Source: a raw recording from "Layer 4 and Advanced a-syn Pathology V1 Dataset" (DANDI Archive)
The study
Alpha-synuclein preformed fibrils, which seed Lewy-like aggregates, were injected into mouse primary visual cortex (V1). Neuronal calcium was then imaged in vivo, in layer 4 at 3-6 months and in another mouse line at an advanced stage.

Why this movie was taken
It is one of many recordings collected to follow V1 activity after injection; it was not chosen for what it shows. Live Scnn1a-Cre:GCaMP8s mouse 1238, 4 months after injection; the file does not say whether it received fibrils or was a control. Two-photon imaging of GCaMP8s, targeted mainly to layer 4 excitatory neurons; it brightens when they fire and does not label aggregates. The run is labelled DG, read as drifting gratings; stimulus times are not stored. Left: fluorescence, fixed contrast. Right: same field, rise above each pixel's 30th percentile in this clip, 0% (black) to +109% (white); fine speckle is noise, embossed edges are tissue motion. The clip is an excerpt (raw frames 845-1444 of 1500, recorded at 10 Hz), 4 raw frames averaged into each, so 0.4 s apart, 0-59.6 s. Frames were rigidly aligned (largest shift 5 px), downsized and smoothed; bleaching was not corrected. Scale not recorded; the picture may be rotated or mirrored.

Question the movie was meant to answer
Which labelled V1 neurons change in calcium signal during a visual stimulation run, when, and how are these changes distributed across cells and time?

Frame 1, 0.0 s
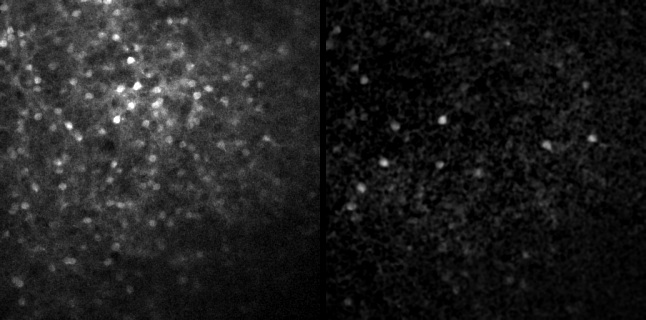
The labelled cells are mostly layer 4 excitatory neurons of V1, the main cortical target of visual input from the thalamus. When thalamic and recurrent excitation drive such a neuron to spike, calcium enters through voltage-gated channels and binds GCaMP8s, which brightens quickly and fades over some hundreds of milliseconds after firing stops. Drifting gratings normally recruit different subsets of neurons according to orientation, direction and receptive-field position. The study asks whether alpha-synuclein pathology alters that activity, but this animal's treatment is unknown and aggregates are not labelled.

The population is sparsely active as the clip opens, about 84 s into the run. Well over a hundred somata are visible, yet only about ten stand clearly above their own low-activity level. These cells are scattered, with quiet labelled neighbours between them, so firing is not confined to one patch. Many of the brightest somata, including most of the dense central group, show little rise; their brightness probably reflects strong expression or high resting calcium rather than current spiking. The active cells may be sharing a preferred grating or firing spontaneously; without stimulus times, one frame cannot tell, nor show whether their calcium is rising or decaying.

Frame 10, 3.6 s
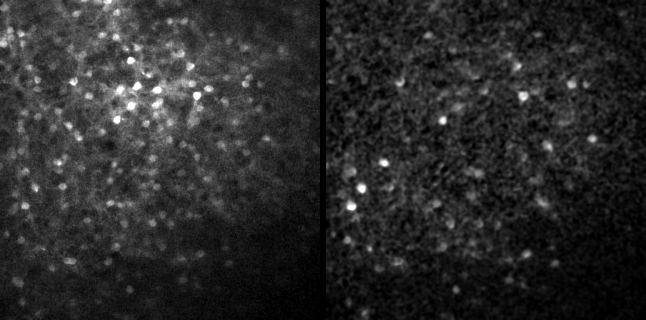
The population goes from a brief lull into broader, staggered activity. Most cells active at the start were losing calcium: by 0.8 s several had faded towards baseline, as expected when firing stops. By 1.2 s a different scattered set had risen, including neurons beside the bright central group. Some of these had faded by 2.4 s, while other neurons joined by 3.2-3.6 s, among them one now very bright at the edge of that group.

A few neurons behave differently. One at the lower edge of the central group stays elevated throughout, and three near one side of the field dim and then climb above their starting level, suggesting repeated or sustained spiking rather than one slow decay. The faint signal between somata also rises, probably from active dendrites and axons, though slight tissue motion may contribute to it.

A new grating could supply this changing drive, as could recurrent activity or a shift in arousal; the staggered recruitment does not separate them.

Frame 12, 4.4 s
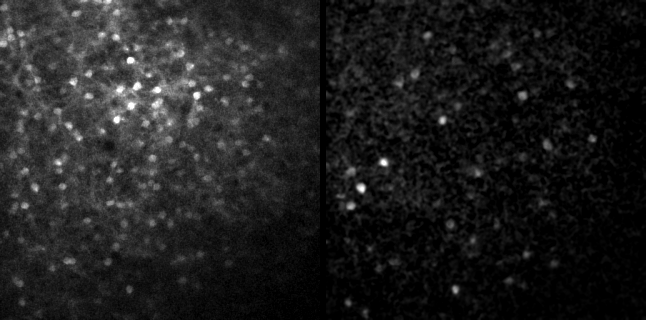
Much of the burst that built up to 3.6 s is now ending, probably because the shared drive to these neurons has weakened. Over 0.8 s most of the moderately active somata, including those beside the bright central group, fade stepwise towards baseline as calcium is cleared and GCaMP8s releases it. The very bright neuron at that group's edge loses about half its rise. The faint signal between somata falls too, fitting less activity in dendrites and axons, although a small focal shift could add to this drop.

The decline is not uniform. Of the three strongly active neurons near one side, two hold almost all their rise while the third fades, so the trio no longer behaves as a unit; the two are probably still spiking. The neuron at the central group's lower edge also remains elevated. Against the trend, one cell far below that group climbs by 4.0 s and holds its rise, and another, on the flank of the central group facing the trio, brightens by 4.4 s. This could be a stimulus ending or changing, or a spontaneous lull.

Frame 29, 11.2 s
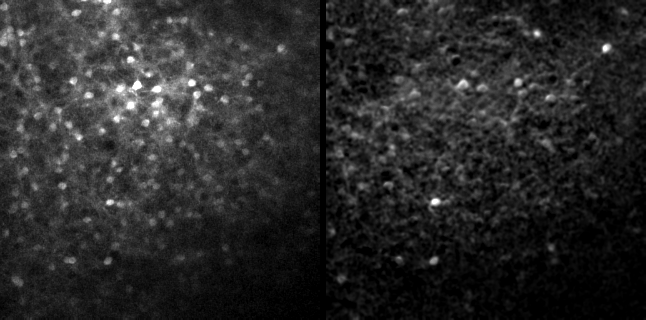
The population falls silent, fires one short episode, falls almost silent again and then begins a broader episode carried by largely different neurons. By 5.2 s the earlier burst has faded and the signal between somata is at its low level. That signal then rises across the field at 6.0-6.4 s, and a small new set appears with it, most strongly a neuron just beside the bright central group that goes from barely raised to the top of the scale in under a second. The two persistent cells near one side re-brighten at the same time, then sink towards baseline after about 8 s. A shared input probably reached all of them.

The cell beside the central group declines slowly but remains clearly elevated through the near-silence at 8.8-10.0 s, far longer than GCaMP8s should take to decay after one brief burst, so it probably kept spiking while its neighbours were quiet.

Between 10.8 and 11.2 s a few scattered somata rise sharply, including one at the far side and one well below the central group. The signal between somata also rises widely, fitting renewed dendritic and axonal activity. Paired bright and dark edges show tissue movement, however, so part of this rise, and of the apparent rise in the central somata, may be displacement. A new grating or an arousal change with movement could explain the switch.

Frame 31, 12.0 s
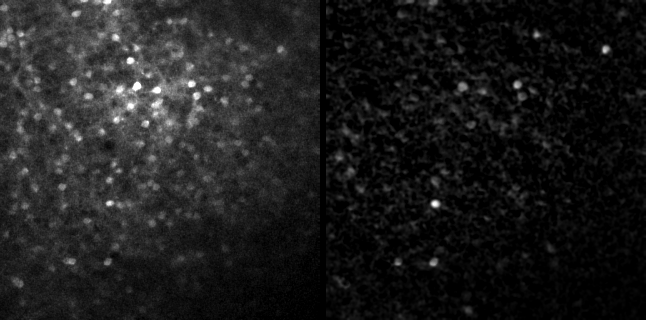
The broad part of the new episode collapses, leaving a small, scattered ensemble of neurons still holding raised calcium. The signal between somata is still widespread at 11.6 s, then drops sharply by 12.0 s as the paired motion edges disappear. Dendrites and axons may have lost a shared burst of input, but the tissue settling back into place or focus could explain much of this fall.

The strongest neuron below the central group stays bright throughout, and two cells farther below it also remain raised. The far-side neuron loses part of its rise, so its firing is probably weakening. Within the central group, the brightest soma changes from a crescent to an evenly raised disc that persists after the edges vanish. Its rise is therefore probably real calcium, not only the displacement suspected at 11.2 s. A neuron beside that group also stays active. Continued firing is likely in the steadiest cells, but 0.8 s is short enough for residual GCaMP8s decay to contribute in the dimmer ones.

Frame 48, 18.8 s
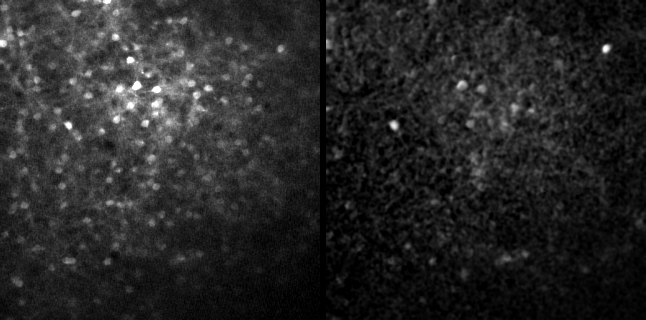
The active ensemble turns over cell by cell, while the surrounding tissue brightens twice. The neuron below the central group sags to about half its peak at 14.0 s, climbs again at 15.2-16.0 s, dims by 17.6 s and is near baseline at 18.8 s. That second rise and several seconds of elevation are too much for decay after one burst, so it was probably firing repeatedly. The two cells farther below it fade over the same interval.

The signal between somata rises across the field at 15.6-16.0 s, about as strongly as at 18.8 s, and one central neuron is brightest at 15.2-15.6 s as it builds. From 15.6 s a neuron on the opposite flank of the central group from the far-side cell appears; it reaches the top of the scale by 17.2 s and remains bright. The far-side cell dims by 13.2 s, then recovers to a strong rise, suggesting renewed spiking. The embossed somata at 14.4 s are mostly tissue motion.

After a lull at 17.6 s, signal between somata rises again, most clearly around and below the central group. With little embossing there, shared dendritic and axonal activity is likely, though a focal shift remains possible. Sensory drive or arousal could cause it.

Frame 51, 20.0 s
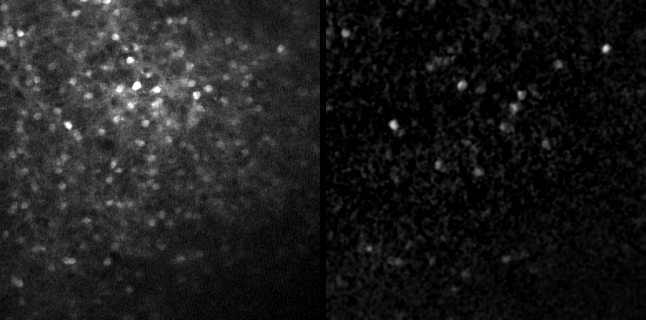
The shared rise resolves into a small, scattered ensemble: the broad activity between somata ends while a new set of neurons holds raised calcium. That signal lasts until 19.6 s, strongest around and above the central group, then drops sharply by 20.0 s. Dendrites and axons have probably lost a common input, though a slight focal shift could add to so abrupt a fall.

Recruitment is staggered. Two central somata fade by 19.2 s as several others climb. A neuron on the central group's far-side flank peaks at 19.6 s and is already dimming at 20.0 s, fitting a short burst. Two cells below the group and one near the field's corner also rise and are still raised at 20.0 s, though some are weakening.

The far-side cell, the opposite-flank cell and the brightest central soma stay raised throughout, so they are probably still firing. Their steadiness while the surrounding signal collapses argues against focus alone. A grating could supply both drives, but spontaneous activity remains possible.

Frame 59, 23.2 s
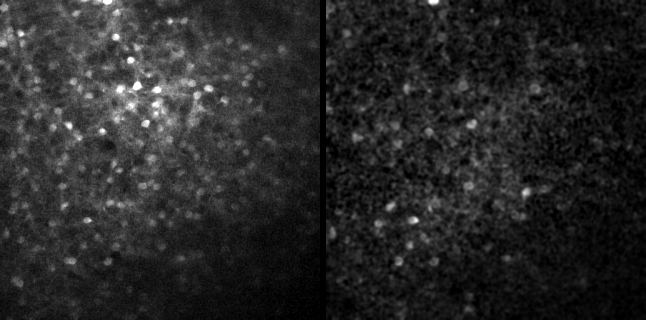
The population sinks into another near-silence, then a different ensemble rises out of it. From 20.0 to 21.6 s the previous set fades almost together, including the central soma and the cells on its far-side flank. The far-side and opposite-flank cells hold out longest, then weaken too. The far-side cell is near baseline by 23.2 s, so its prolonged firing is probably ending, whereas the opposite-flank cell falls to about a quarter of its peak at 21.6 s and then recovers part of its rise. Because the signal falls across the whole field, a small focal or brightness shift may deepen this lull.

Recovery is staggered. A neuron below and to the far side of the central group appears faintly at 22.0 s and climbs steadily. By 23.2 s a loose group well below the centre has risen sharply, as has a cell at the field's edge above. Distinct somata with little embossing make new spiking likely. Signal between somata rises alongside, fitting shared dendritic and axonal drive. A new grating could recruit this different subset, but so could spontaneous or arousal-linked activity.

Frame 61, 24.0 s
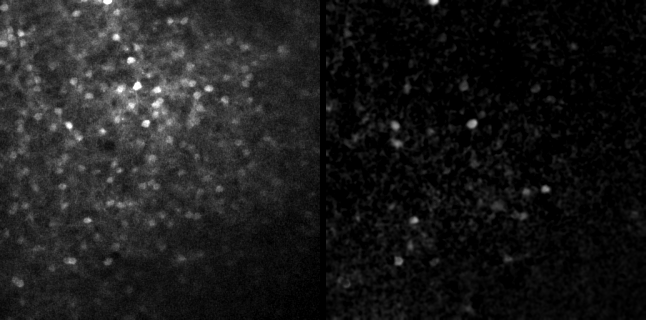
The broad drive ends again within a second, and the ensemble is handed over cell by cell. Signal between somata is still widespread at 23.6 s, then falls sharply across the whole field by 24.0 s. Dendrites and axons have probably lost a common input, though a focal or brightness shift may add to so uniform a drop.

Within the loose group well below the centre, two neurons fade first, as expected after a short burst. The strongest holds until 23.6 s before weakening, while one lower cell stays raised. The neuron that had climbed below and to the far side dims as its outer neighbour rises. Both are visible together at 23.6 s, so these are separate cells rather than one displaced soma. A pair on the opposite flank, one of them the cell active there since 15.6 s, also brightens and, with a soma at the lower edge of the central group, stays raised through the collapse, so these cells probably kept firing.

The shared signal has now peaked near 3.6, 6.4, 11.2, 15.6, 19 and 23.2 s. The intervals vary by more than a second but average about 4 s, which suggests timed stimuli without yet establishing them.

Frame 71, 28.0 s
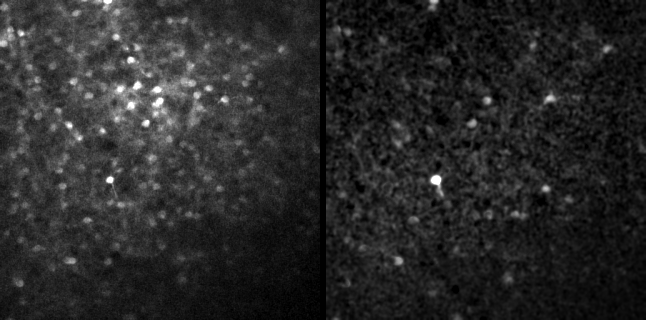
Activity passes through several neurons in turn, then a single cell below the central group gives the strongest rise of the interval. After a dip at 24.8 s, the opposite-flank pair recovers by 26.0 s, joined by an adjacent third cell at 26.8 s, and all three fade by 28.0 s. The outer neighbour far below holds a strong rise from 25.2 to 27.2 s, longer than one brief burst explains, while the soma at the central group's lower edge peaks at 27.2 s.

Between 27.2 and 28.0 s the cell below the group goes from barely visible to the top of the scale, and a thin process, probably a dendrite, lights up with it. An intense spike burst would fill both with calcium. Some nearby faint somata also change, so a focal shift carrying this cell into plane remains possible. Two other neurons rise alongside it, one central and one on the far side.

Signal between somata returns by 26.8 s and persists at 28.0 s, so this episode has not clearly ended on the suspected schedule.

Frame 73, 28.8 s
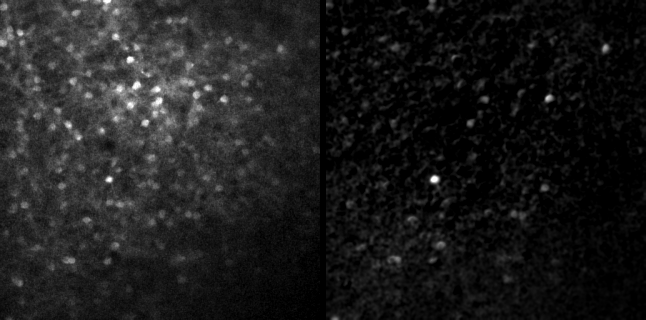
The strongly firing neuron below the central group is coming down from its peak while the shared signal around it collapses. Its soma is still near the top of the scale at 28.8 s, but the bright patch is smaller. Its process dims by 28.4 s and is almost gone by 28.8 s. Thin dendrites usually clear calcium faster than somata because they have more membrane for their volume, so this order fits a burst that is ending. A small focal shift could also hide the process: crescent-shaped edges show the tissue moving at 28.8 s, and the haze falls mainly in the upper and central field while persisting lower down.

Two central somata fade steadily, and a short row of cells below brightens at 28.4 s, then weakens. The far-side neuron remains raised; its brief dip and recovery may be motion. One soma well below the centre newly appears, either spiking or moving into plane. This ending roughly fits the suspected spacing, but movement makes it weak evidence.

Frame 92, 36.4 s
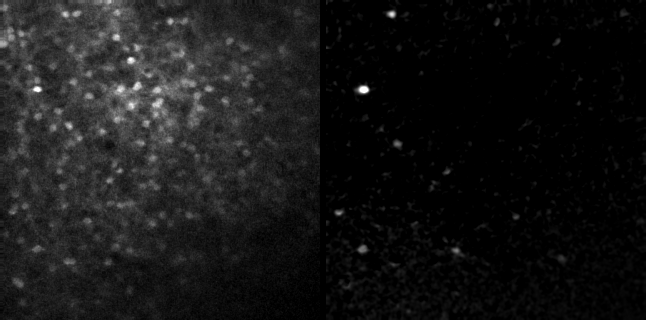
The population passes through another near-silence and then concentrates its activity in a few neurons, one firing very strongly. The intensely active cell below the central group dims in steps from 28.8 s and is barely raised by 32.8 s. This soft tail fits slowing spiking plus GCaMP8s decay; a focal jump alone would probably end more abruptly. A close neighbour peaks separately at 35.2 s, after a gap, so these are two cells rather than one displaced soma. Another neuron just above them rises at 30.0 s, sinks by 32.8 s and returns at 34.0 s, suggesting two bursts.

Two cells near the field's corner are strongest at 31.2-31.6 s. On the opposite flank, an edge neuron fires in two bouts: it brightens at 33.6-34.0 s, sinks almost to baseline by 34.8 s, then climbs to the top of the scale within about a second and stays there, which suggests an intense spike burst and continued firing. Two neurons below it flash at 35.6 s, when a thin process also appears; one holds its rise to 36.0 s.

Shared signal between somata rises only weakly here, at 31.6, 34.0 and 35.6 s, with near-silence at 32.4-32.8 s. The first and last keep roughly the suspected 4 s spacing; the middle one comes with tissue movement.

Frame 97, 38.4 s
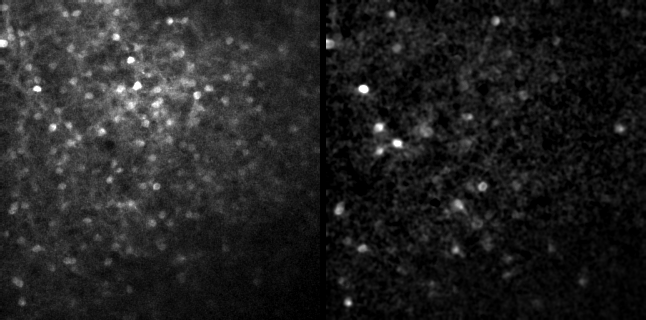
A new, broader ensemble assembles around one neuron that keeps firing strongly. The opposite-flank edge neuron stays near the top of the scale throughout; with almost three seconds of high calcium since its last surge, it is probably still spiking. At 36.8 s other activity is sparse, and the crescent on a bright central soma is mostly tissue motion.

Recruitment is then staggered. A far-side cell, lower than the one active at 11-20 s, appears at 37.2 s and a corner neuron by 37.6 s. Three close neighbours below the edge neuron rise sharply between 37.6 and 38.0 s and strengthen by 38.4 s. Two of them are the cells that flashed at 35.6 s. Only one belonged to the trio active at 26.8 s, whose other two members now show little rise, so this neuron joins different partners on different occasions. That would fit overlapping tuning or local input rather than a fixed group. Below the central group, one soma brightens with a short process, and another appears at 38.4 s as a ring, as expected when calcium brightens cytoplasmic GCaMP8s around a largely indicator-free nucleus.

Signal between somata returns unevenly, dipping at 37.6 s, so dendritic and axonal drive is likely, with movement contributing. Meanwhile, a cell near the upper edge fades, so the change is not uniform.

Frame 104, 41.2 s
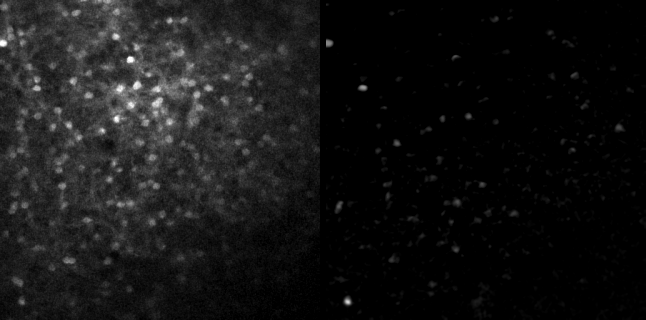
The ensemble shuts down in stages, and the shared signal, which peaks near 39.2 s, then falls across the whole field. The local trio on the opposite flank does not end as a unit: two members fade by 39.2 s, while the third holds until then and dims by 40.0 s. Shared input may have recruited them together, but their firing probably lasted for different times. Below the central group, the ring-shaped soma peaks at 38.8 s and is nearly gone by 40.0 s, fitting a short burst.

Against this decline, a soma at the central group's lower edge, the one that was active at the start of the clip, rises abruptly by 39.6 s, then weakens. The strongly firing edge neuron outlasts the trio and is still raised at 41.2 s, though at less than half its peak, so its spiking is probably slowing. One corner neuron stays bright throughout.

Signal between somata drops sharply from 40.4 to 41.2 s. Dendrites and axons may be losing common drive, but so uniform a loss, with a motion crescent on one central soma, suggests a focal or brightness shift adds to it and may exaggerate the last somatic dimming.

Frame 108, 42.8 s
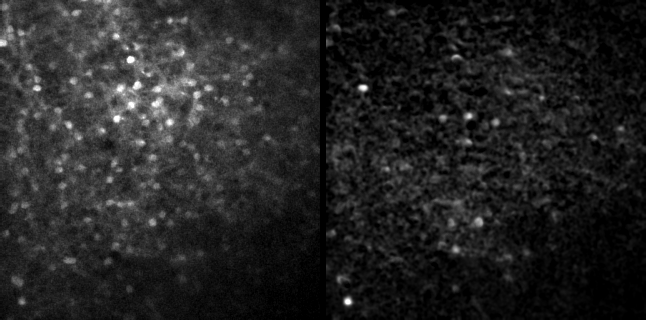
The population touches another near-silence and then starts a new episode, in which a shared rise spreads and a few neurons strengthen. At 41.6 s almost every cell is near its low level except one corner neuron, which stays clearly raised throughout and is probably still spiking. Signal between somata then builds at 42.0-42.4 s and covers most of the field by 42.8 s, fitting returning dendritic and axonal drive. Embossed edges and a dark patch beside one central soma show tissue movement at 42.8 s, so focus probably adds to this rise.

Three somata along the central group's lower edge rise over successive frames, the middle one first, which suggests real firing beneath that movement. The opposite-flank edge neuron had sunk to about a quarter of its peak by 41.6 s; at 42.8 s the same soma jumps back to near the top of the scale, so a second strong bout of firing is likely. Two cells well below the group brighten at the same moment, where spiking is likely but displacement could contribute. A different cell, cut by the field's border, fades instead.

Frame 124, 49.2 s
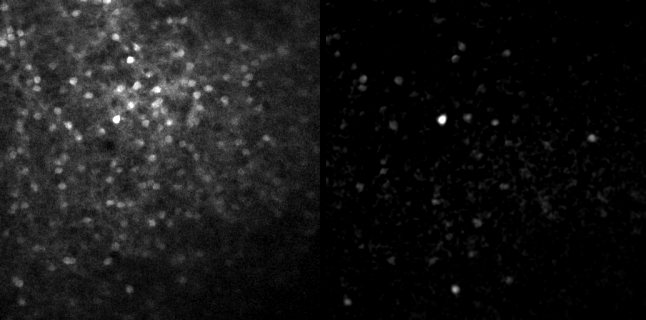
Firing passes between neighbouring neurons, then becomes concentrated in one cell at the central group's lower edge. The middle of the three somata there is bright through 44.0-45.6 s and weakens from 46.0 s, just as the neighbour on its opposite-flank side, until then only modestly raised, climbs. That neighbour reaches the top of the scale by 46.4 s and stays near it at 49.2 s, so it is probably spiking repeatedly; the third stays modestly raised throughout.

The opposite-flank edge neuron stays near the top of the scale until about 46.4 s, long after the motion edges of 42.8 s fade, supporting real firing. A cell touching it lights up at 45.2-45.6 s, and both then dim. The long-active corner neuron fades from 46.0 s as its firing winds down. A far-side cell, the one raised when the clip opened, is strong at 46.8-48.0 s, then weakens, while a soma far below the group strengthens by 49.2 s.

Signal between somata falls by 44.0 s, peaks again at 46.8 s and collapses by 49.2 s. Shared input may be ending, but so uniform a loss probably includes a focal or brightness shift that exaggerates the late dimming; the strongest cell persists despite it.

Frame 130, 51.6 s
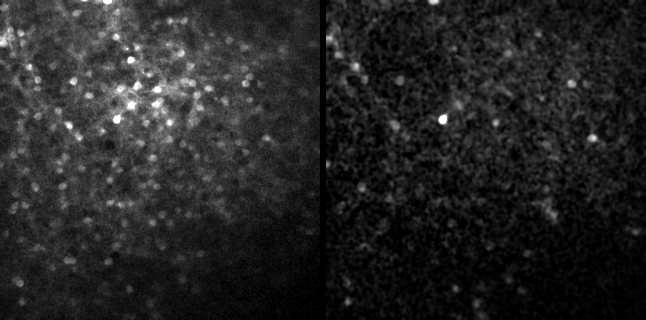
One neuron keeps firing through two swings of the shared signal, and a new, wider episode builds around it. The strong cell at the central group's lower edge stays at the top of the scale, now for over four seconds, so it is probably spiking repeatedly. The third soma of that row strengthens around 50.0-50.8 s and then dims, while the middle one fades out, so the neighbours again peak at different times. The soma far below the group also weakens steadily.

Signal between somata rises slightly, dips at 50.4 s, then spreads over much of the field by 51.6 s. Recruitment is staggered: an upper-edge neuron climbs first, a cell above the far-side neuron appears at 51.2 s, and several cells near the opposite-flank edge brighten by 51.6 s. The far-side neuron, raised throughout, also strengthens. Returning dendritic, axonal and recurrent drive is likely, though a focal or brightness shift may inflate the shared rise. A short elongated patch below the far-side cell, perhaps a dendrite, brightens intermittently.

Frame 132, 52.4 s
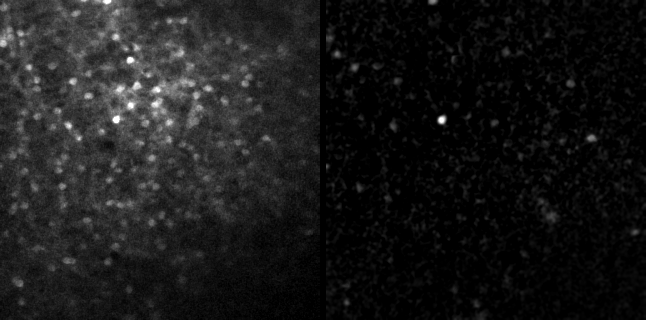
The wider episode ends within 0.8 s, leaving one neuron still strongly active. Signal between somata drops first, mostly by 52.0 s, while many recruited cells are still clearly raised and fade mainly afterwards. This order would fit dendrites and axons losing shared drive and clearing calcium quickly while somata hold it longer. However, nearly every cell is dimmer by 52.4 s, so a focal or brightness shift probably adds to the loss.

The cells do not decline in step. The far-side neuron weakens from 51.6 s, whereas the cell above it holds its rise at 52.0 s and then fades sharply. The opposite-flank edge cells also sink but remain faintly raised, within what residual GCaMP8s decay could explain. The elongated patch below the far-side cell is clearest at 52.0 s, against the shared decline, which favours local dendritic calcium, though movement could expose it. The strong cell at the central group's lower edge shrinks only slightly from its saturated peak, so it is probably still spiking.

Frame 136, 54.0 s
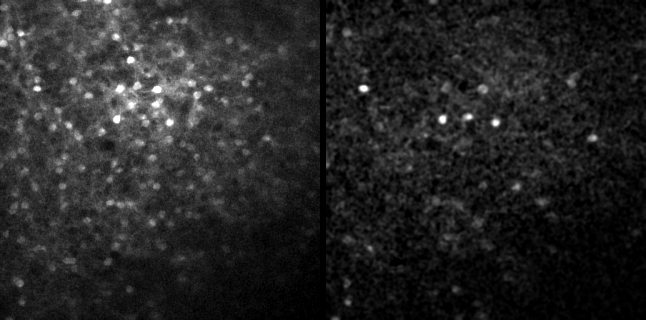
A new episode builds in stages, led by one neuron that fires strongly before the wider drive returns. This is the opposite-flank edge neuron again, in its third strong bout: silent at 52.4 s, clear at 52.8 s and at the top of the scale from 53.2 s. That steep rise while most neighbours are quiet fits an intense spike burst, and its persistence suggests continued firing.

The row at the central group's lower edge then becomes co-active. Its long-active cell has stayed strongly raised for more than 7 s, the middle soma strengthens from 53.2 s, and the third first dims, then climbs steeply by 54.0 s. Unlike their earlier staggered peaks, all three are now high together, suggesting brief overlap in their input. The far-side neuron, nearly at baseline by 53.2 s, also recovers.

Signal between somata appears first in the lower field and spreads widely by 54.0 s. Shared dendritic and axonal drive is likely, though a focal shift may contribute to it and to the weaker central somata.

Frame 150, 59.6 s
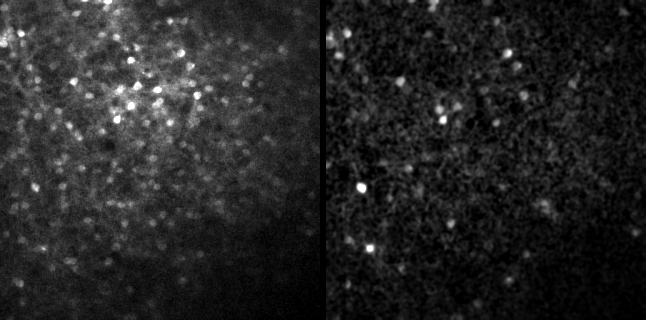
The population trades its ensemble once more: the neurons that led the last episode drop out one by one while others, mostly elsewhere, fire up. The opposite-flank edge neuron dims from 54.4 s and is down to about a quarter of its peak by 56.0 s, so this bout was shorter than its earlier ones. The lower-edge row separates again: the middle soma fades first, the third weakens gradually from 56.8 s, and the long-active cell stays raised, now for over 13 s. Two somata just above that cell join from 57.6 s. The far-side neuron sinks to near baseline by 58.8 s.

One neuron far below the opposite flank is strong from 56.0 s. Another above it, one of the trio that fired in the first seconds, is modestly raised until 57.2 s and then reaches the top of the scale in about a second, so its firing sharply intensified; the first strengthens with it, suggesting a brief common input. A neuron above the central group strengthens by 59.6 s.

Shared signal eases after 54.0 s but never falls to its earlier lows, and by 59.6 s is about as high as before, so the last seconds lack a near-silence. Across the clip, activity is sparse, scattered and staggered, and several cells recur. Its shared rises return about every 4 s, which favours timed visual drive, although without stimulus times this remains an inference.

